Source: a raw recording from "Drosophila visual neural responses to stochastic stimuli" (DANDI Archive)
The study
The authors altered ion channel expression in single cell types of the fly motion-detection circuit to ask how the timing of excitatory and inhibitory inputs sets the speed tuning of the direction-selective T4 and T5 cells.

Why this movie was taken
It is one of many recordings, from control and manipulated flies, made to measure visual responses; it was not chosen for what it shows and may be uneventful. Tm3 neurons, excitatory medulla inputs to T4, are imaged by two-photon microscopy (930 nm) in the optic lobe of a living female Drosophila with RNAi against the potassium channel slowpoke in Tm3. They carry the voltage indicator ArcLight, which dims slightly on depolarisation. One grey panel shows fluorescence at fixed contrast. There are 195 frames, each averaging 4 raw frames (about 0.31 s), from 0 to 59.69 s, using the stated 13 Hz; a series header says 3 Hz, taken to be an error. Visual stimuli were used, but their content and times in this clip are not stored. Averaging and smoothing may hide fast or small signals. Stored frames appear already motion-corrected, so black margins or jumps may occur; stripes or uniform flicker are probably stray stimulus light. Bleaching is uncorrected, scale unrecorded, and orientation may be rotated or mirrored. No structures are labelled.

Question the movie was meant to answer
Does ArcLight fluorescence in these Tm3 neurons change during the visual-stimulus session, and if so where and with what time course?

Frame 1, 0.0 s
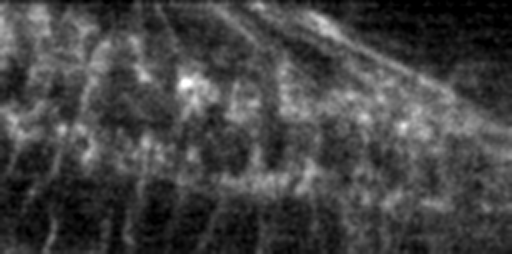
These are Tm3 neurons, columnar cells that carry visual signals through the medulla of the fly's optic lobe. From other work, each Tm3 cell has a cell body in the medulla cortex, branches in the outer medulla layers, a terminal in the inner medulla around layers 9 and 10 where it excites T4, and an axon continuing to the lobula. Lamina neuron L1 provides major input, and Tm3 depolarises to brightening as part of the ON pathway.

Here the cells form two bands of knobbly, varicose neurites joined by sparse thin processes, with fine, roughly parallel fibres leaving one band, as expected of repeated columns with layered arbors. These bands are probably different medulla layers, but without labels I cannot say which is outer. The oblique bundle along the tissue edge may be a fibre tract.

Slowpoke encodes a calcium- and voltage-activated potassium channel that helps repolarise membranes, so its knockdown might enlarge or prolong Tm3 depolarisations and alter the timing of excitation to T4. ArcLight should report depolarisation as slight dimming. For now the brighter clumps mostly reflect dense membrane or strong expression, not more hyperpolarised cells; one frame gives only a baseline and cannot show whether Tm3 is responding.

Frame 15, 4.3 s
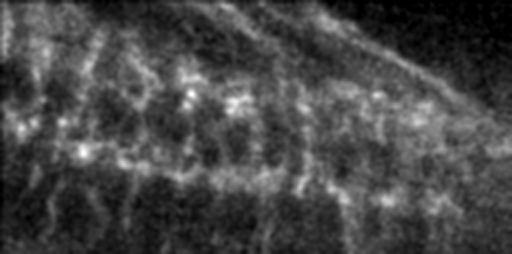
The fly's brain is already being jolted in depth, so the optical section repeatedly cuts different parts of the Tm3 arbors. At 1.2 s the beaded process dissolves and neurites bridge the two bands; by 1.5 s the opposite view appears, with one branch cluster gathered into a rounded tuft, and by 1.8 s the arbors are back where they were. The tissue then rests until 3.1 s, makes a shallow excursion at 3.4 s and returns. By 4.3 s the brightest cluster has lost its main bright spot, a looped neurite and a bright swelling in the other band have come into view, and a process further along runs between the bands.

Neurites cannot regrow that fast, and depolarisation would dim ArcLight in membrane that stays in place rather than swap one set of branches for another. In living flies, muscle contractions and other body movements displace the brain; which acted here is unknown. The connecting processes strengthen the reading of repeated Tm3 columns with layered arbors. Tm3 may be responding, but losses and gains of brightness across these shifts cannot be read as voltage, and between them no coherent dimming stands out.

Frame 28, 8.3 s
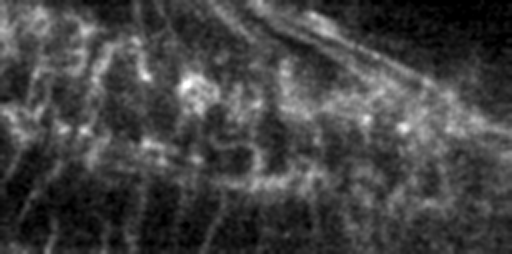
The fly's brain is rocking back and forth through the imaging plane, so the same Tm3 arbors are being cut at alternating depths. The looped neurite seen at 4.3 s is gone by 4.9 s, when the earlier view with its bright varicosity returns. That view holds until about 6.2 s, the loop reappears briefly at 6.5 s, and a longer excursion brings it back at 7.7 and 8.0 s. By 8.3 s the tissue has probably passed to the opposite side: the short process with a swollen tip, already present at 4.9 and 7.1 s, is sharp, and a hooked neurite now spans the gap between the bands. Each displacement is thus brief and reversible, and the arbors swing past their resting level on the way back, as after a stroke and rebound.

The bright cluster now appears as a rounded tuft around dimmer spaces, probably one column's branches cut at a new level. Body movement such as muscle contraction could drive this, but the spacing is uneven. Resting Tm3 views here are about 2 to 4% dimmer than those at 1.8 to 3.1 s. That is a shared dip too small to see by eye, and on its own it cannot be assigned to voltage.

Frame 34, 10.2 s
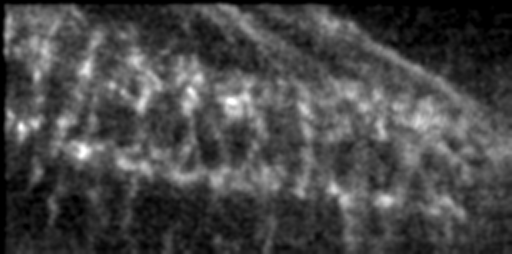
The fly's brain settles for about 1.2 s and then lurches again, bringing another depth of the Tm3 array into the imaging plane. Between 8.3 and 8.6 s the hooked neurite gives way to a view that holds until 9.8 s: one beaded process runs between the bands to a pair of small varicosities, and the bright tuft is again a compact clump. The fine cross-branches beside that process fade gradually, so slight drift probably continues.

By 10.2 s, within one frame interval, the clump has broken up, a bright swelling appears in the band giving rise to the fine fibres, and several processes cross between the bands. The swelling and a long crossing process resemble the 4.3 s view, so the tissue has probably returned toward that depth. The repeated crossings further support columnar Tm3 arbors linked across layers.

During the steady stretch no coherent ArcLight dimming stands out by eye. Small voltage responses could still be present, but the brightening at 10.2 s cannot be taken as hyperpolarisation.

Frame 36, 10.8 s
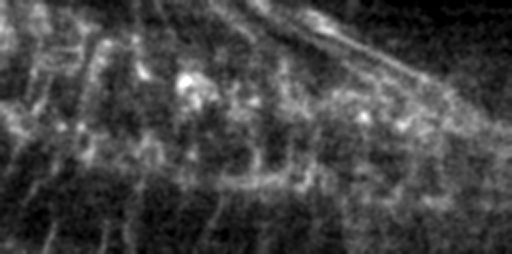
The fly's brain swings on through the imaging plane, crossing in about 0.6 s from the depth seen at 10.2 s to one resembling 8.3 s. At 10.5 s the Tm3 arbors look blurred and mixed: the swelling in the fibre-bearing band and the looped neurite persist faintly while the rounded tuft is already appearing. The tissue was probably moving while that averaged frame was collected. By 10.8 s the tuft is sharp around its dim centre, a short process ends in a bright tip, and the loop and swelling are gone. This excursion therefore continued to the other side, so the rocking recurs, though not at even intervals.

The oblique bundle now resolves into several thin parallel strands, strengthening its reading as a fibre tract.

Many Tm3 varicosities look dimmer at 10.5 s, but blurring explains this better than depolarisation, since the tuft brightens as its neighbours fade. No ArcLight voltage response can be separated from motion here.

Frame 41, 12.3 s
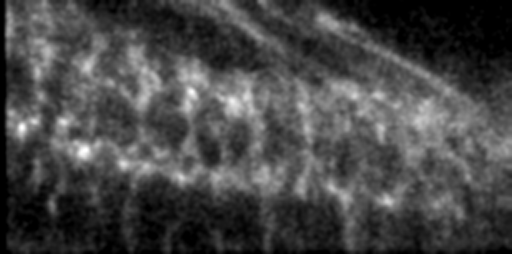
The fly's brain settles for about 0.9 s, then jumps to another depth, exposing a different cut through the Tm3 array. From 11.1 to 12.0 s the beaded process seen during the earlier pause is back. It reaches the same pair of varicosities, and a fine fibre leaves from beside them. This may be a single Tm3 neurite giving off arbors in both bands before continuing as an axon, although overlapping cells could look the same.

By 12.3 s, within one frame interval, that process is gone. Several neurites now cross between the bands around dark rounded spaces, and a bright swelling lies in the fibre-bearing band, resembling the 10.2 s depth. The spaces probably hold unlabelled neurites of other columnar cells or glia. A widening blank margin suggests sideways movement too.

During the pause, Tm3 shows only small fluctuations in sharpness, with no evident shared ArcLight dimming. The brighter crossings at 12.3 s are newly sectioned membrane, so they do not indicate hyperpolarisation.

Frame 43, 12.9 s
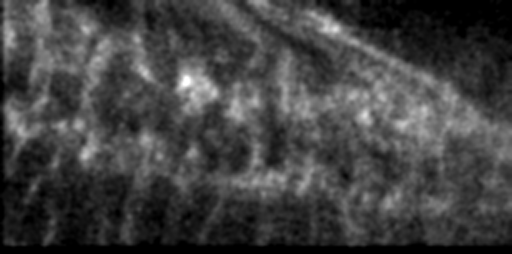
The fly's brain keeps moving through the imaging plane, carrying the section in about 0.6 s away from the level where Tm3 neurites bridged the two bands. At 12.6 s the arbors look intermediate: the bridges are thinner and fainter, and the branches above one of them are already gathering into a broad clump. By 12.9 s most central bridges are gone, and the clump is a rounded tuft with one very bright varicosity, much like the 8.3 and 10.8 s views.

A second, dimmer tuft sits beside it across a dark gap. This spacing fits arbors of neighbouring columns, though each tuft may contain branches of more than one cell. More fine fibres now leave the other band at a slant, probably axons entering the section along their oblique course.

That band's bright varicosities fade while the tuft stays bright. Such mixed changes fit displaced membrane better than a shared Tm3 depolarisation, so ArcLight still gives no readable voltage response.

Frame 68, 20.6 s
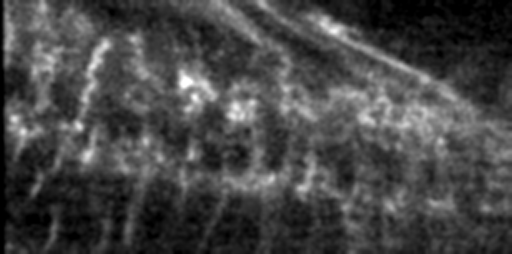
The fly's brain spends most of this interval near one depth, but two more full excursions and a shallow one interrupt it. By 13.5 s the beaded process is back; at 14.5 s it thins as neurites bridge the bands, the opposite tuft side follows at 14.8 s, and rest returns by 15.1 s. A shallow drift passes at 16.6 s. From 17.5 to 18.5 s the tissue stays displaced for about a second: the process breaks up, slanting neurites appear beside it and the bright tuft weakens. At 18.8 s the tuft side follows, and rest holds from 19.4 to 20.6 s.

At 19.4 s the beaded process runs almost without a break through its paired varicosities into the slanting fibre, strengthening the idea that one Tm3 neurite continues as an axon, though overlap remains possible.

In matched resting views the Tm3 arbors are about 3% brighter at 19.4 to 20.6 s than at 13 to 17 s, a change shared across the arbors and too small to see by eye. Depolarisation would dim ArcLight, so this could be recovery from a slight depolarisation, but drifting laser power or gain would look alike. There is no sign of heavy bleaching. The local swaps at 18.2 s fit displacement better than voltage.

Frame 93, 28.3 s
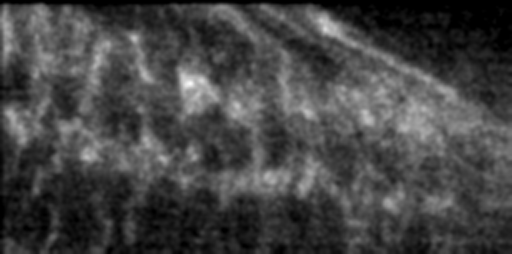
The Tm3 arbors dim together by about 5% between roughly 21 to 22 s and 27 to 28 s, a change hidden from the eye by the fly's moving brain but present in matched resting views. ArcLight dims on depolarisation, so a small, slow Tm3 depolarisation is one reading; a fall in excitation power would also dim every arbor, and stimulus times are unknown.

The brain keeps returning to one resting depth, with the same arbors at 20.9 to 21.8, 23.7 to 25.5 and 26.8 to 27.7 s. Between these come a shallow excursion at 22.2 s, a softening at 23.1 s and one deeper lurch. By 25.8 s the beaded process has vanished and the bright tuft has faded, while the fibre-bearing band lights up as a row of swellings. At 26.2 and 26.5 s the tuft gathers on the opposite side before rest returns. At 28.3 s the process is fading again, so another drift has begun.

At 24.6 s the beaded process passes through its paired varicosities into the slanting fibre with hardly a gap, the best support so far for one Tm3 axon, though overlap is not excluded. The opposite brightness changes in the two bands at 25.8 s could suggest layer-specific voltage signals, but branches were lost and blurred too, which favours displacement.

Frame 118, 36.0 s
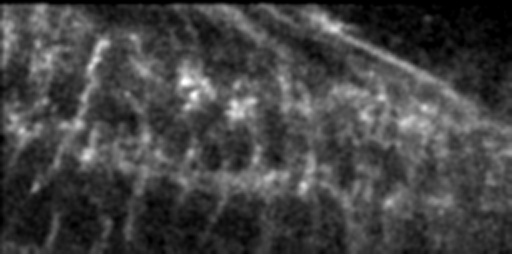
The Tm3 arbors brighten together and then dim again in this interval, rising about 4% from the level at 27 to 28 s to a high near 31 to 32 s and falling back by 36.0 s. The dimming could be a slow ArcLight depolarisation signal, but a change in laser power or gain would also be shared by all arbors.

The fly's brain interrupts this with three excursions. Neurites bridge the bands at 29.8 s and the tuft side follows at 30.5 s; a similar, shallow pair comes at 32.3 and 32.6 s. The deepest runs from 34.2 to 34.8 s, when the beaded process fades and smears and bridges frame dark rounded spaces. At 35.1 s both bands blur during the return, and rest is regained by 35.7 s. The repeated order, bridge level first and tuft level next, fits a single stroke with rebound better than random drift.

The slanting fibre joins the paired varicosities most clearly at 33.5 and 36.0 s, so the single-axon reading holds up, though overlap is still possible. Short neurites bridge the bands at fairly regular intervals, as expected of repeated columns.

At 36.0 s the brightest varicosity of the main tuft is about 10% below its resting mean, while the paired varicosities are not weaker. The tuft was similarly weak at 34.2 s as an excursion began, so a slightly different depth explains the local part best.

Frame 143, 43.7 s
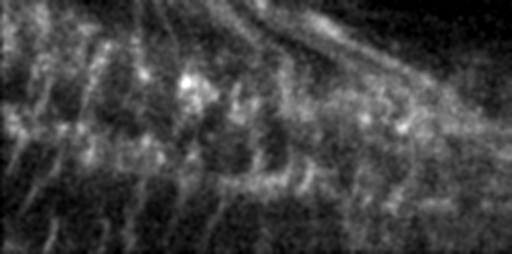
The fly's brain makes three full strokes through the imaging plane, each cutting the Tm3 arbors first at the bridge level and then at the tuft level. At 37.2 s the beaded process breaks up, neurites frame dark rounded spaces and a bright swelling appears in the fibre-bearing band; at 37.8 s the tuft side follows. After rest from 38.2 to 40.3 s the bridges return at 40.6 and 40.9 s, and at 41.2 s they are weak, the process fades and the main tuft gathers around one bright varicosity. Rest at 41.8 to 42.5 s is followed by bridges at 42.8 and 43.1 s, a blurred frame at 43.4 s and the tuft side again at 43.7 s.

At 42.5 s the process again meets the slanting fibre through the paired varicosities. At 43.7 s the fibre persists while the process thins, as expected if one tilted axon spans several depths, but also if two cells overlap.

In matched resting views the Tm3 arbors brighten together by about 4 to 5%, from a low at 36 to 37 s to a high between 39.4 and 42.5 s. The main tuft's bright varicosity, weak at 36.0 s, has recovered by 38.5 s. Slight displacement probably explains that local loss, whereas the shared rise could be Tm3 repolarising, or a change in illumination.

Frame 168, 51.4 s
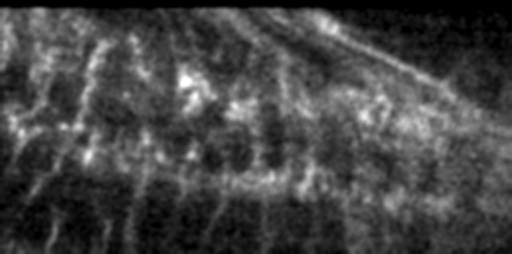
The Tm3 arbors are at a shared low near 45.5 to 46.6 s and then brighten together by about 6% to 51.4 s. Because depth changes little over this stretch, displacement is an unlikely cause. As depolarisation dims ArcLight, the rise could be Tm3 repolarising from a slow depolarisation, but increasing laser power or gain would raise all arbors in the same way.

The fly's brain makes one more fast excursion first. From 44.6 to 44.9 s the beaded process dissolves and both bands blur together, probably because the tissue moved while those frames were being averaged, and at 45.2 s the tuft side follows. From 45.5 s the process, paired varicosities and main tuft are back and persist to 51.4 s, the longest stretch without a deep lurch, with only shallow dips at 46.8 and 48.3 s. A blank margin growing from 48.9 s suggests slow sideways drift, corrected by alignment.

At 51.4 s the beaded process again lines up with its slanting fibre. A neighbouring neurite bends into its own varicosity cluster, from which another slanting fibre leaves. This repeated arrangement supports a column-by-column Tm3 plan, though overlapping cells remain possible.

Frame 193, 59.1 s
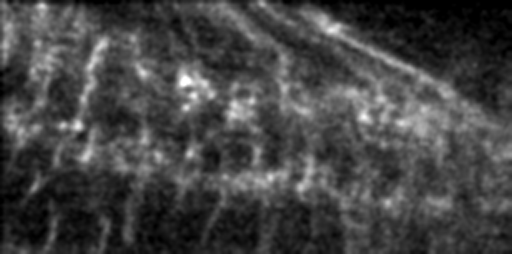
The Tm3 arbors dim together by about 5 to 6% from 50 to 51.4 s to a low at 55.4 to 56.6 s, then recover by 59.1 s. Similar lows came near 26, 36 and 46 s and highs near 21, 31, 41 and 51 s, so the tissue's fluorescence is cycling about every 10 s. The swing grows with the brightness of the labelled membrane, so it is not a uniform film of stray light, and it reads the same in resting and displaced views, so depth does not explain it. A slow Tm3 voltage response to a repeating stimulus would fit, with the dim phase as depolarisation. Cyclic laser power or detector gain would too, especially as both bands and the oblique tract take part.

The fly's brain makes three more strokes. The first blurs the arbors at 51.7 to 52.0 s. The second begins at 53.8 s, when the beaded process thins and a neighbouring neurite links the bands, deepens at 54.2 s and swings to the tuft side at 55.1 s. The third comes at 56.9 to 57.5 s, and rest holds from 57.8 s.

At 56.6 s the beaded process runs almost unbroken through its paired varicosities into the slanting fibre. By 59.1 s the fibre is interrupted while the process stays sharp, as expected of a tilted axon partly leaving the section, though overlapping cells remain possible. Whether slowpoke knockdown altered any response needs stimulus times and control flies.

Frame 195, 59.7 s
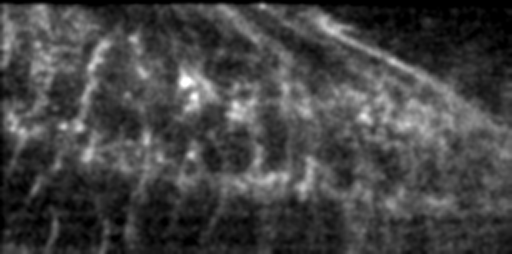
The fly's brain drifts only slightly in the last 0.6 s, so the section stays near its resting depth and grazes the same Tm3 arbors at a marginally different level. The beaded process remains in place. The slanting fibre, interrupted at 59.1 s, is more continuous at 59.4 and 59.7 s, as expected if a tilted axon is moving back into the section. Under the neighbouring tuft, a thin neurite links to the fibre-bearing band most clearly at 59.4 s. By 59.7 s another neurite, nearer the beaded process, passes through that band into its own fine fibre. These repeated links fit the columnar Tm3 plan, though overlapping cells remain possible.

The paired varicosities weaken by a few percent while the main tuft's brightest spot holds, so displacement is likelier than a shared depolarisation. The arbors as a whole show no clear change over these three frames, which are too short to follow a cycle lasting about 10 s. Smaller or faster Tm3 responses could be lost in the motion and averaging, and the effect of slowpoke knockdown remains untested here.

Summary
Tm3 neurons carry visual signals through the medulla and, with Mi1, supply most synaptic contacts onto T4 (PMC5435463); from other work they depolarise to brightening. Here their ArcLight-labelled membranes form two bands of varicose arbors joined by thin processes, with slanting fibres leaving one band. This fits repeated columns with layered arbors, although the layers cannot be named.

The clearest event was movement of the fly's brain through the imaging plane throughout the clip. About 23 excursions, from shallow drifts to deep lurches, began 0.9 to 4.3 s apart (median 2.2 s), including 1.2, 4.3, 10.2, 14.5, 25.8, 34.5, 37.2, 43.1 and 54.2 s. Most swapped one set of branches for another and returned within about 1 to 2 s. The longest stretch without a deep one was 45.5 to 51.4 s. The same branches vanished and returned, so they were displaced rather than remodelled. Muscle contraction or other body movement probably drove this.

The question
ArcLight fluorescence did change beyond what motion explains, but the cause is open. The labelled arbors brightened and dimmed together by about 5% from high to low, roughly every 10 s: high near 1, 11, 21, 31, 41 and 51 s, low about 5 s later, with the weakest cycle at 11 to 20 s. The change appeared in both bands and the oblique tract. It grew with local brightness, which rules out uniform stray light, and kept its timing whether resting or displaced views were used. The dim phase could be a slow Tm3 depolarisation to a repeating stimulus; cyclic laser power or gain could look the same. A similar period was clear in another slowpoke-knockdown fly and weaker in one control, but not evident in a second control. A rhythm shared between flies suggests an external clock and cannot be credited to the knockdown. No local or layer-specific response could be separated from motion, faster ones may be hidden, and without stimulus times the effect of slowpoke knockdown is untested.

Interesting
First, each clear excursion had the same order: neurites bridging the bands came first, a rounded tuft at the opposite level followed within about 0.3 to 0.9 s, then rest. This suggests one stroke with rebound, and it was not tied to the 10 s cycle. Four other flies of the dataset moved far less. I am confident of the sequence, not its cause. Filming legs and proboscis while tracking depth would test this.

Second, a beaded process meets a slanting fibre through paired varicosities, most clearly at 19.4, 24.6 and 56.6 s. It may be one Tm3 neurite with arbors in both bands and a continuing axon. I am moderately sure, since cells may overlap. Sparse labelling with a depth stack would decide.

Third, the shared 10 s cycle is real in the fluorescence but only tentatively Tm3 voltage. A co-expressed, voltage-insensitive membrane marker, with the stimulus log, would separate voltage from laser power and motion.

